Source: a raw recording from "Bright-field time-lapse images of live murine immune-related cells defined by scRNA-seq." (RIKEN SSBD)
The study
The depositors filmed single live mouse cells in bright field, then isolated each with an automated cell picker and profiled it by single-cell RNA sequencing, which gave its type. One set covers three cell lines (T cell, leukemia, hematopoietic progenitor); another covers primary blood CD4+ T, CD8+ T and B cells.

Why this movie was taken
It is one of many recordings pairing a label-free movie with a sequencing-defined type; it was not chosen for an event. This cell was assigned to the T cell line; the lines were apparently imaged as a mixture (inferred from the file name). Nikon Ti2-E, 20x objective, one focal plane, 30 frames, 1 min apart, 0 to 29 min. Grey levels are optical contrast and depend on focus; there is no reporter. The field is 32 x 32 µm, enlarged 4x to 0.08 µm per pixel, so fine detail is interpolated. The crop appears re-centred on the cell in each frame (inferred), so travel cannot be read and surrounding objects may shift. No treatment or control is recorded; medium, temperature and substrate are unknown.

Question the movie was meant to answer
No specific question is stated for this movie; what can be seen of this cell's outline, size and internal texture over 29 min, and do they change or stay the same?

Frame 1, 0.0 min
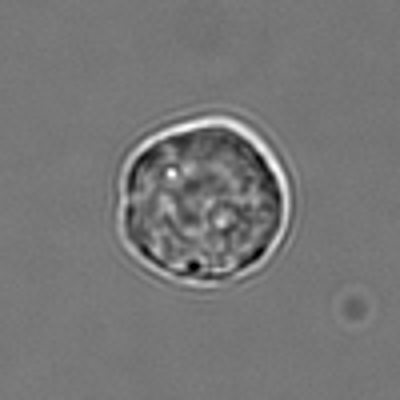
The system is one mouse T-line cell, alone in the medium, intact and roughly rounded. Its actin cortex under the plasma membrane sets the outline, pulling the surface in against internal pressure, while membrane folds and microvilli hold spare area for shape change. In lymphoid lines generally, a large nucleus fills most of the cell, leaving a thin cytoplasm with mitochondria, vesicles and lipid droplets. Lymphocytes can polarise and crawl when adhesion or chemokine signals break cortical symmetry; without them they often stay round. The recording will follow outline, size and texture for 29 min before the cell's RNA is read, with no stimulus recorded.

The cell now measures about 13 µm across, larger than a typical resting blood T cell and in keeping with a growing line. Its membrane is continuous and sharply refractile, but slightly angular, with one blunt corner and a shallow notch on one flank, so cortical tension is probably not uniform. There is no leading edge, uropod or large bleb. The interior is mottled, and no nuclear border can be traced confidently. A highly refractile granule and a dense-looking body near the cell edge could be lipid droplets or vesicles at different depths; contrast alone cannot identify them. Neither division nor death is evident.

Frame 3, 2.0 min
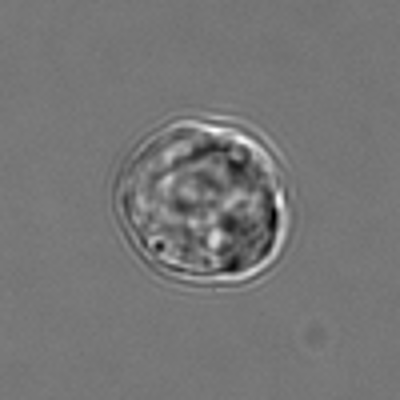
The T-line cell is rearranging its surface and contents within minutes while keeping its size, still about 13 µm across. The blunt corner seen at the start flattens by 1 min, and by 2 min the margin bulges gently elsewhere, which fits a cortex whose local tension keeps shifting rather than a stable front.

The dense body beside the membrane shifts along the periphery by about 20° in each minute, nearly 40° in all. In the first minute the rest of the contents turn the same way, clockwise, by roughly a similar angle. In the second, a refractile body across the cell appears to move further, about 55°, and no common turn can be made out; identities between frames are uncertain. The loose cell may be rolling, or its cytoplasm may be moving; the outline does not turn with them as a rigid shell.

By 2 min, a curved boundary lies inside the bulging side, separating a smoother peripheral zone from the mottled interior. It could be a membrane fold, the base of a broad, shallow bleb, or the nuclear edge. A tilt or focus change could also expose it, since the refractile rim thins there.

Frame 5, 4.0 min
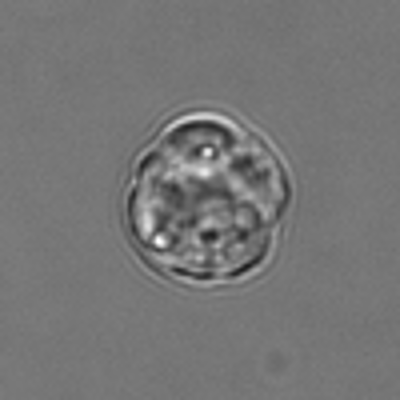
The T-line cell has gone from a nearly smooth outline to a lobed one. Its longest span stays near 13.5 µm while its narrowest falls to about 11.6 µm, and its projected area is now about a tenth below that at 0 min. The refractile rim fades over the same minutes, so a changed focal height could account for part of this, and loss of volume is not shown. The smooth peripheral zone seen at 2 min persists at 3 min with a clearer inner boundary, and a dome about 6 µm wide stands there by 4 min. This favours a real surface bulge over a focus effect. A second broad lobe ends in a sharp cleft on the flank, and smaller notches mark the opposite side.

Probably the actomyosin cortex contracts unevenly, pushing cytoplasm out where it is weak or detached from the membrane, with surface folds supplying the area. A granule at the base of the dome suggests that organelles may enter too. The one-sided cleft does not resemble a cytokinetic furrow, and nothing has fragmented.

The dense-looking body near the membrane turns bright almost in place, so its darkness probably reflected depth rather than composition, and in-plane rolling is no longer evident.

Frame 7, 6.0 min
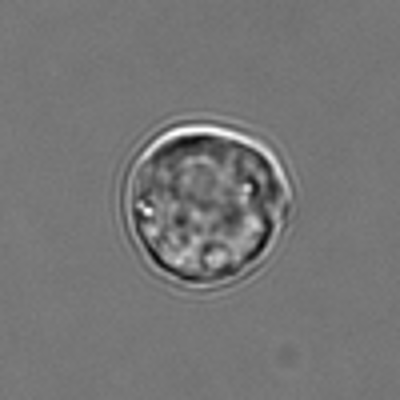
The T-line cell withdraws or spreads out its lobes within two minutes and is nearly round again at about 13 µm, so the surface deformation was reversible. By 5 min the tall dome has given way to two broad, shallow lobes; by 6 min most of the margin is smooth, leaving a small shoulder and notch on one flank. Cortical actin probably reassembled under the bulging membrane and myosin pulled it in, as in bleb retraction in other cells.

The contents turn at the same time: the granule at the dome's base, a rounded vesicle-like body and probably the peripheral granule all shift clockwise, by roughly 40-70°. This revives the in-plane rotation that I said was no longer evident at 4 min. The granule seems to stay with the lobe at 5 min and lies near the shoulder at 6 min, so the cell may be rolling. A bulge travelling around the cortex and dragging cytoplasm is another possibility, and one-minute sampling cannot separate them.

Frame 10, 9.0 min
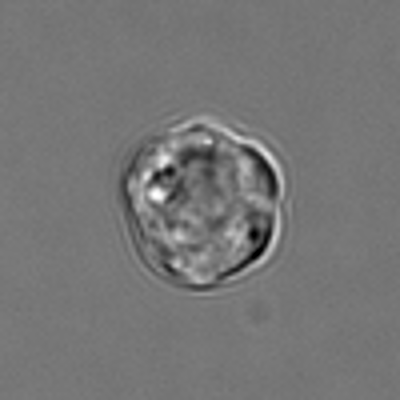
The T-line cell enters a second round of surface deformation, so the near-round state at 6 min was a pause. At 7 min the shoulder has broadened into a shallow bulge with a smooth zone beneath it, and by 8 min the outline is gently angular. Lobing sharpens in the last minute: by 9 min there is a low peak and a rounded side lobe bounded by notches. Its longest span stays near 13 µm, which fits recurrent local weakening and contraction of the actomyosin cortex without a lasting front.

The contents keep turning clockwise. From 6 to 7 min the interior turns together by only about 10°. The granule near the shoulder then shifts a further 40-45° by 8 min, nearly 60° in all, while the opposite granules probably turn less. Unequal movement favours cytoplasmic flow or tilting over purely rigid rolling. The dark spot near the granule's 8 min position may be the same granule at another depth.

Refractile bodies now cluster beside a smoother central region, possibly the nucleus, though its border is incomplete.

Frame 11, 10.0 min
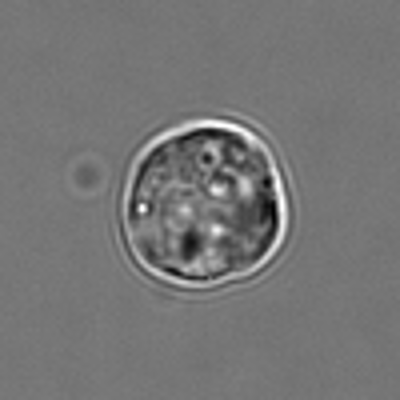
The T-line cell smooths its surface again, ending the second round of lobing within a minute of its sharpest point. The peak and side lobe seen at 9 min are gone, leaving a gently uneven outline with one shallow notch. Its longest span is still about 13 µm, but its projected area reads about a tenth larger than a minute earlier just as the refractile rim brightens, which points to a change of height or orientation rather than growth. Two cycles of lobing and rounding fit a cortex that yields locally and is then probably restored by actomyosin contraction.

The contents look so different that few bodies can be matched. The cluster of refractile and dark bodies may have moved across to the opposite side of the cell, while a sharp granule lies by the membrane and a blurred dark body lies deeper in. The smoother central region is lost among these bodies, which weakens its reading as a nucleus fixed in this view. The membrane now has an even refractile rim all round, so the cell has probably tilted, rolled or changed height relative to the focal plane, and some smoothing could reflect a different optical section.

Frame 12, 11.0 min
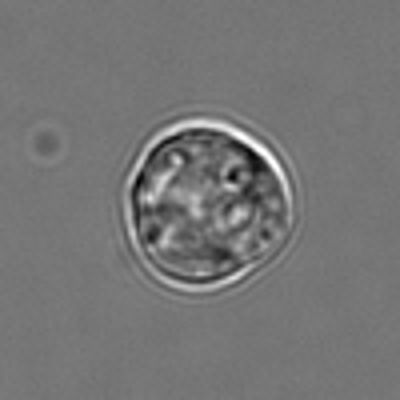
The T-line cell keeps turning its contents, this time more coherently, while its surface begins to depart from round again. Three bodies can be matched with fair confidence: the ringed dark vesicle-like body, the dark spot beside the membrane and the deeper dark body. Each shifts clockwise by about 40-45° in one minute, though they lie in different parts of the cell. Such similar angles favour whole-cell rolling for this interval, more than the unequal movement seen earlier did; a swirling cytoplasm remains possible. The sharp peripheral granule is not securely matched and may have changed depth.

The cell now has a blunt corner beside a flattened, slightly notched flank, and its refractile rim thins at the corner. Size stays near 13-14 µm. The notch does not clearly follow the contents, so the cortex is probably being remodelled locally during the turn, although tilt could account for part of the change. This may start a third round of lobing, but no distinct dome has formed.

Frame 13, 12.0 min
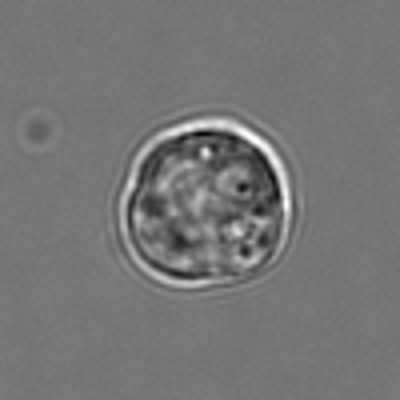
The T-line cell keeps rolling clockwise, and this time part of its surface seems to turn with its contents. The ringed dark body, the dark spot near the membrane, a central refractile body and the dark body on the opposite flank each shift by about 22-28°, and a bright granule by about 35°, with radial positions mostly kept. The deeper dark body, if correctly matched, turns about 50°, so some independent flow or tilt remains.

The blunt corner and its neighbouring notch also advance about 25-30°. This strengthens whole-cell rolling over a cytoplasmic swirl and qualifies my 11 min view that the notch does not follow the contents. On the opposite flank, another notch deepens almost in place, probably through local cortical contraction. Size stays near 13.5 µm and no dome forms.

The dark body now sits off-centre in a pale oval about 3 µm wide, possibly a vacuole with an inclusion, and more dark spots appear beside the corner; both could reflect a changed focal depth.

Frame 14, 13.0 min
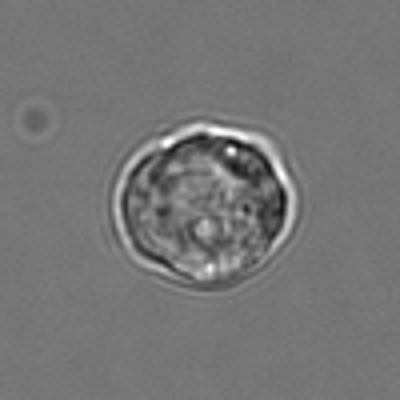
The T-line cell begins a third round of surface deformation, as the change at 11 min had hinted. Within a minute the nearly smooth membrane gains several low corners separated by shallow dents and a flattened, folded flank. Size stays near 13.5-14 µm, so uneven cortical contraction is probably reshaping the surface rather than shrinking the cell. A thin, smooth strip with a weak refractile rim lies outside a bright granule at one margin, and may be a shallow bleb or an out-of-focus fold.

Clockwise turning continues. The bright granule shifts by about 25° while moving outward, and the dark body, if correctly matched, by about 15-20°. The blunt corner and both notches may have advanced about 25-45°, which fits rolling with tilt and local remodelling.

The pale oval is no longer seen around the dark body, weakening the vacuole reading. A pale round body and a smoother central area appear instead. The latter could be nucleus, but its border is incomplete, and a different optical section could explain both.

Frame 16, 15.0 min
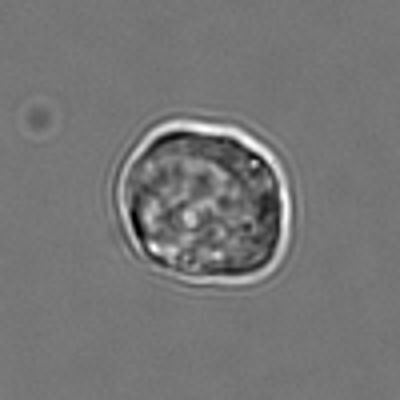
The T-line cell stops turning, at least in its best-tracked contents, while its cortex keeps remodelling. The bright granule and the dark body each advance about 25° clockwise by 14 min, then hold their angles to 15 min. Matching steps and a shared pause favour whole-cell rolling that stalled, perhaps on weak contact with the substrate; the other bodies are less securely matched.

The outline changes during that pause: the peak near the granule at 14 min is replaced by 15 min with a flat flank between blunt corners and a broad shoulder opposite. Uneven cortical tension can therefore probably reshape the surface without rolling. No dome forms, so this third round stays milder than the first, at about 13-14 µm.

The weak-rimmed margin narrows to a small gap at 14 min, then regains a continuous rim, fitting a retracted shallow bleb or a fold returning to focus. A curved boundary now sets off a peripheral crescent holding the granule. It may be the nuclear edge, but is incomplete.

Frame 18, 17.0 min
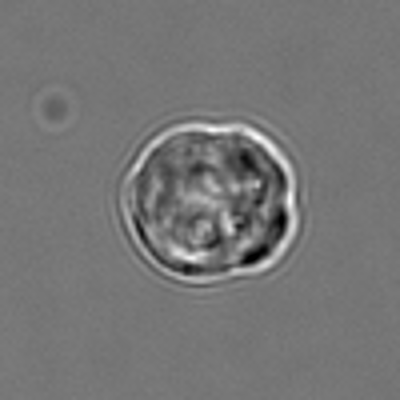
The T-line cell remodels its cortex again with little turning, strengthening the 15 min view that surface deformation does not need rolling. At 16 min only shallow dents interrupt the outline; by 17 min a low, rounded lobe about 7 µm wide stands between two notches where a blunt corner had been. Probably cortical contraction at the notches squeezes the surface outward between them, or locally weak cortex yields to internal pressure. The cell spans about 13-14 µm, so nothing suggests net swelling.

The bright granule holds its angle to 16 min, and if correctly matched shifts only about 15° clockwise by 17 min as it moves inward and blurs. A central refractile body and a dark strip by the membrane stay nearly in place.

The interior texture still changes markedly, with dense-looking patches under the lobe, so organelles are moving or the cell is tilting through focus. The curved boundary seen at 15 min is lost, weakening its reading as a nuclear edge.

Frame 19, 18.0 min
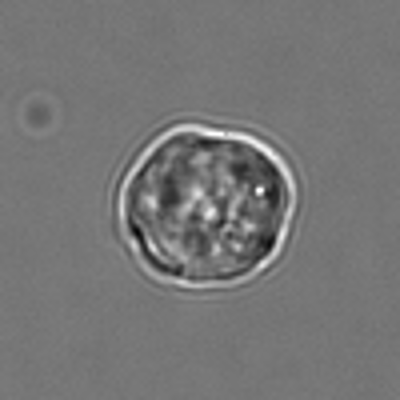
The T-line cell flattens the low lobe within a minute of its appearance, so this bulge was as transient as the earlier ones. Its two bounding notches become a nearly straight flank, while the cell still spans about 13-14 µm. Cortical actomyosin probably pulled the bulge in, though tilt could hide some of it.

The surface remains active elsewhere: a blunt corner stands beside a dent that stays almost in place, and a shallow swelling forms on the flank next to the former lobe. Beneath that swelling, the dark strip by the membrane thickens into a crescent with a sharp inner edge. This may be a small bleb or membrane fold lifting from the deeper cytoplasm, but a changed optical section could look similar.

The contents show no shared rotation. A compact granule sharpens close to where a blurred one lay at 17 min, while the central texture is replaced by scattered spots. Tilting or organelle movement through focus explains this better than in-plane rolling.

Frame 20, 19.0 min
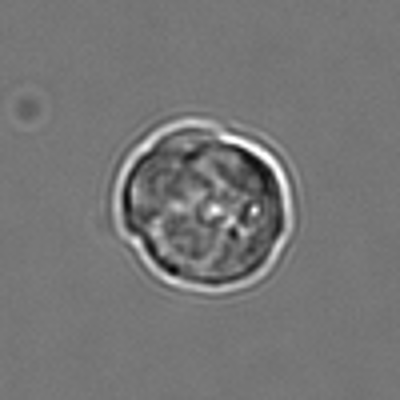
The T-line cell pushes out a new lobe, so its cortex is still cycling between bulging and retraction. The blunt corner seen at 18 min grows within a minute into a rounded lobe about 6 µm wide and only about 1 µm high. The dent beside it barely moves but sharpens into an abrupt step, so the lobe was probably held there by a contracted or stiffer band of cortex while cytoplasm pressed out next to it. A fairly smooth zone lies beneath the lobe, bounded inward by a partial dark edge, as in the earlier dome. This resembles a broad, shallow bleb, though an overlapping membrane fold could give the same step.

On another flank, the crescent thins and loses its sharp inner edge while a notch forms at one end. A small bleb may have been drawn in, or a fold may have left focus.

The compact granule, if the same one, turns about 20-25° clockwise, while the central refractile body and the crescent's dark end stay almost in place. That favours local organelle movement over whole-cell rolling. The cell still spans about 14 µm.

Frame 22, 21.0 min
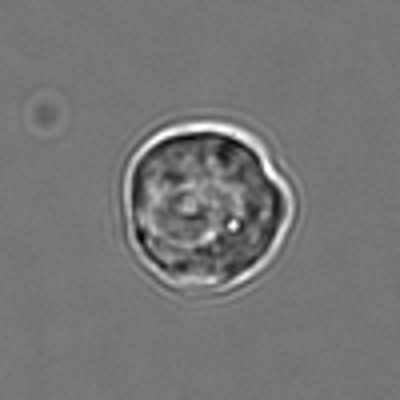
The T-line cell draws its lobe back in by 20 min, leaving a low peak and a straight flank, then buckles elsewhere: by 21 min a sharp notch sits beside a blunt lobe, and the margin below the granule flattens. The cell stays near 13.5-14 µm, so cortical actomyosin is probably still tightening in some places while others yield.

The compact granule hardly turns by 20 min, then shifts about 35° clockwise and roughly 1 µm inward. If the new notch derives from the straight flank, it advances about as far, which suggests partial rolling. But the blunt corner below it and the dark strip on the opposite margin stay nearly in place, so the cell is not turning as a rigid body; organelle flow or tilt must contribute.

A ringed body near the centre at 20 min is followed by a smoother area about 6 µm wide, partly bounded by a refractile arc around a similar body. These might be nuclear edge and nucleolus, but the border is incomplete and a changed optical section could produce it.

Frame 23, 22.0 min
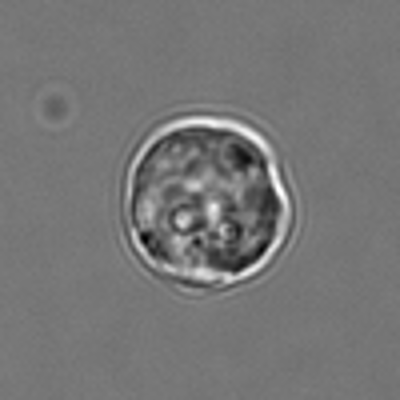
The T-line cell relaxes its sharpest surface fold within a minute: the notch opens into a shallow dent, and the lobe beside it subsides to a low corner. The cell stays near 13-13.5 µm, so locally contracted cortex has probably slackened or the lobe has been drawn in, without measurable shrinkage.

The dent, corner, granule and dark patch under the adjoining flank all shift roughly 10-20° clockwise, fitting slight partial rolling, but the dark strip on the opposite margin again stays nearly in place. The granule also changes from a sharp point to a blurred ring, so it has changed depth.

The ringed body, if the same one, moves about 1 µm off-centre and gains a sharp dark border, while the arc and smoother area around it vanish. This weakens my 21 min reading of nucleolus and nuclear edge; a vesicle or droplet is as likely. Along the flattened margin, a refractile band now lies just inside a thin dark edge, possibly a membrane fold or shallow bleb, or a tilted rim.

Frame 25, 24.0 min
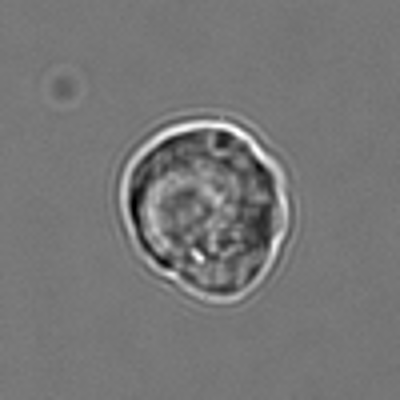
The T-line cell is inflating a new lobe, its largest bulge in several minutes, which lengthens the cell from about 13.5 to 14.2 µm, roughly the span it already reached at 15 min. The weak margin noted at 22 min bows outward with a faint rim at 23 min, then by 24 min becomes a broad, tapered lobe with a continuous refractile rim and a notch on one side. This favours a shallow bleb over a tilted rim. Probably contracting cortex elsewhere drove cytoplasm into the weak patch. A small pale blister outside a straight dark edge on the neighbouring flank may be a second bleb.

The cell also turns the other way. Contents and surface shift together by about 30° anticlockwise between 23 and 24 min: the dark body near the opposite membrane, the weak margin that becomes the lobe, and the interior pattern as a whole, after a small clockwise turn of about 10° in the minute before. A shift shared by so many parts fits whole-cell rolling in reverse better than local organelle flow. The bright rod-like granule would then come from the more distant of the two earlier granules, though its changed shape leaves that unsure.

A pale arc partly encloses a rounded interior region at both 23 and 24 min, modestly reviving the nuclear-edge reading, though its size and texture change.

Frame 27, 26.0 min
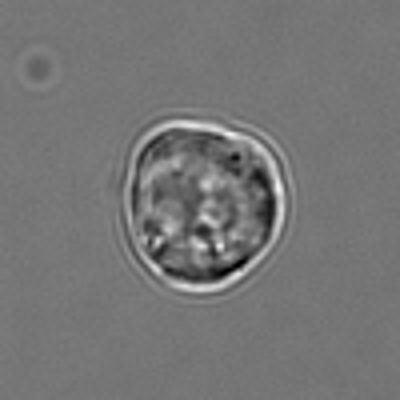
The T-line cell pulls its large lobe in by 25 min, leaving a blunt corner that is rounded by 26 min, and its longest span returns from about 14.2 to 13.5 µm. Both notches that bounded the bulge region smooth out. Where the small blister stood, only a weak rim remains at 25 min, then a continuous one, fitting bleb retraction by rebuilt cortical actomyosin or a fold leaving focus.

Turning follows the retraction. The granule and the dark body near the membrane hardly turn by 25 min; then the granule, a deeper dark body and a nearby bright spot, if matched correctly, shift clockwise by about 30-40°, and an outline corner by roughly 30°. The anticlockwise turn at 24 min therefore did not last. The dark membrane-side body turns only about 20° while moving inward, so tilt or internal flow accompanies the rolling.

The pale arc survives into 25 and 26 min, supporting a nuclear edge, yet it barely turns; a nucleus lagging behind flowing cytoplasm is possible, but its border remains incomplete.

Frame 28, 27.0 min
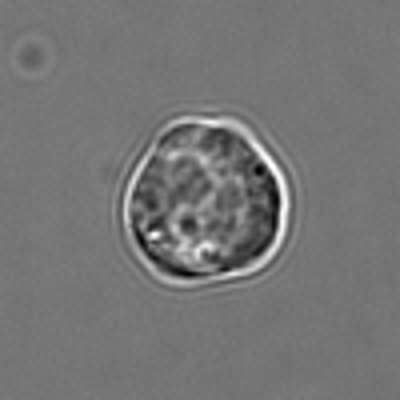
The T-line cell rolls about 30° clockwise in a minute while its surface becomes angular again, so the rounding after the large lobe's retraction was another pause. The dark spot near the membrane, the deeper dark body and probably the dark membrane-side strip shift by about 28-40°. The flattened flank next to that strip seems to move with them, becoming a shallow dent, so surface and contents probably turn together. The small bright granule beside the opposite flank stays in place, unless a different body has come into focus there.

A new dent and straightened flanks set off a broad, low dome about 7 µm wide, without clear enlargement: the cell spans about 13-13.5 µm. Uneven actomyosin contraction remains the likeliest cause.

The pale arc now also turns by about 30°, if correctly matched, so the lagging nucleus I suggested at 26 min is not supported. It continues into a pale mesh around two rounded compartments, which could be nuclear lobes or cytoplasm between organelles; a different optical section could also reveal them.

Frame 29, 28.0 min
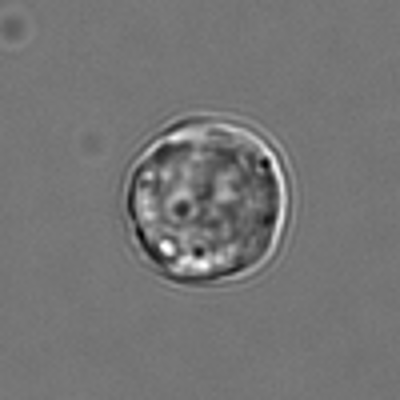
The T-line cell rounds up within a minute, so the angular shape at 27 min was another passing deformation. The broad dome subsides and most dents smooth out, leaving a small notch beside the bright granule. The span stays near 13 µm, so cortical slackening or actomyosin retraction probably restored the outline without clear shrinkage.

The ringed dark body turns roughly 35-45° clockwise, but the pattern near the membrane best matches the previous minute with no turn: the dark membrane-side spot keeps its angle and the bright granule drifts slightly anticlockwise. Core and periphery therefore seem to move differently, which favours internal flow or tilt over whole-cell rolling. Rolling would still be possible if these membrane-side bodies are not the ones seen a minute earlier.

The refractile rim turns dark along one side, and a pale crescent appears inside a dark edge where the dome had been. This may be a membrane fold or shallow bleb, but tilt or changed height could produce both. The pale arc and mesh vanish as brighter bodies cluster near the margin, weakening the reading of nuclear lobes.

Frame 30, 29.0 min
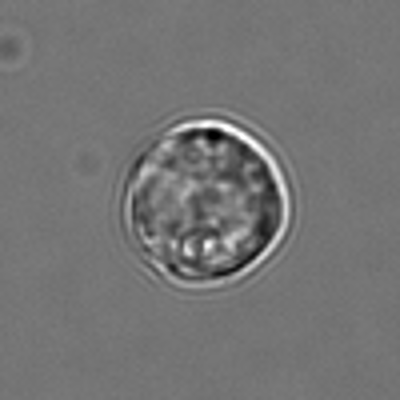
The T-line cell ends the recording still remodelling its cortex: within a minute the rounded outline gains a blunt corner between two flattened flanks, while its longest span stays near 13-13.5 µm. The refractile rim returns where it had turned dark and weakens on another flank, and a thick rim replaces the pale crescent. A shallow bleb may have been drawn in, but a changed height or tilt explains this rim reversal at least as well.

Few contents can be matched. The ringed dark body disappears, and paired bright bodies under a dark arc lie near the former bright granule. If these and the dark membrane-side patch derive from earlier bodies, they shifted anticlockwise by unequal amounts, so tilt or organelle flow is likelier than simple rolling.

Over 29 min, the cell bulged, rounded and intermittently turned without lasting polarity, division or evident death. Its mean diameter ends about 4-6% below the start, no more than it varied along the way with the strength of the rim, so a net loss of size is not established. Uneven actomyosin tension probably drove the shape cycles; a nuclear border was never established.

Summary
This T-line cell behaves as a living cell with a restless cortex but no lasting front or rear. Its outline probably reflects actomyosin tension working against internal pressure: where the cortex weakens or detaches, cytoplasm bulges out, and rebuilt cortex draws it back. Membrane folds probably supply the spare area.

The cell starts slightly angular at 0 min, raises a dome about 6 µm wide at 4 min, and is nearly round by 6 min. It lobes again by 9 min and smooths by 10 min. Milder reshaping at 13-15 min leads to brief lobes at 17, 19 and 21 min. The largest late lobe, at 24 min, stretches the cell to about 14.2 µm and is withdrawn by 25 min. Angular and round shapes alternate from 27 to 29 min.

The contents also turn intermittently, mostly clockwise. The clearest turns shared by the whole interior are about 20° clockwise at 12-13 min and about 30° anticlockwise at 23-24 min, with a near standstill at 15-17 min. Matched bodies also turn clockwise at 10-12 and 25-27 min. Whole-cell rolling fits these intervals best, with tilt or organelle flow added; at 27-28 min the core seems to turn while the periphery does not.

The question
The movie answers the question partly. For the outline the answer is clear: it changes repeatedly and reversibly, as the angular (0 min), nearly round (10 min), lobed (17 min), dented (22 min) and single-cornered (29 min) frames show. Projected size changes little: the longest span stays between about 13 and 14.2 µm and the mean diameter between about 12.2 and 13.3 µm. The area reads about a tenth low around 3-6 and 9 min and again at the end, mostly when the refractile rim weakens, so focus may cause much of this; volume cannot be measured from one plane. Internal texture stays mottled but its pattern changes within a minute or two, so that most neighbouring frames match hardly better than distant ones. Another T-line cell in the set, rounder and with a thicker rim, keeps its pattern from minute to minute, so the change is not imaging noise. Rolling, organelle movement and focal depth all contribute and cannot be separated, so few bodies can be followed for long. No nuclear border is established, and neither division nor evident death is seen.

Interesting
1. The cell lobes and rounds repeatedly, with most bulges lasting one to three minutes. In other cells a bleb expands in 10-30 s and is retracted over 1-2 min by contraction of a rebuilt cortex (PMC4632591), so the timing fits, but one-minute sampling would miss most expansions. Two other T-line cells in the set also change shape, so this is not peculiar to one cell. It could be bleb-like cortical cycling in a cell without polarising cues, or a response to stress. I am confident of the shape changes, not of the mechanism. Live F-actin and membrane markers, faster imaging, myosin inhibition and a viability dye would test it.

2. The turning is mostly clockwise, stalls and resumes, and reverses once. It could be rolling on weak contact, driven by the cell or by fluid flow, or cytoplasmic swirling; the reversal argues against one steady flow. I am moderately sure of rolling at 12-13 and 23-24 min and unsure of its cause. Surface-bound beads plus an organelle dye, with fixed cells as controls, would separate these.

3. Granules switch between bright and dark, and a pale arc at 23-27 min encloses a rounded region. The granules could be lipid droplets or vesicles, and the arc a nuclear edge; confidence is low for both. Neutral-lipid, lysosome and DNA dyes with z-stacks would identify them.

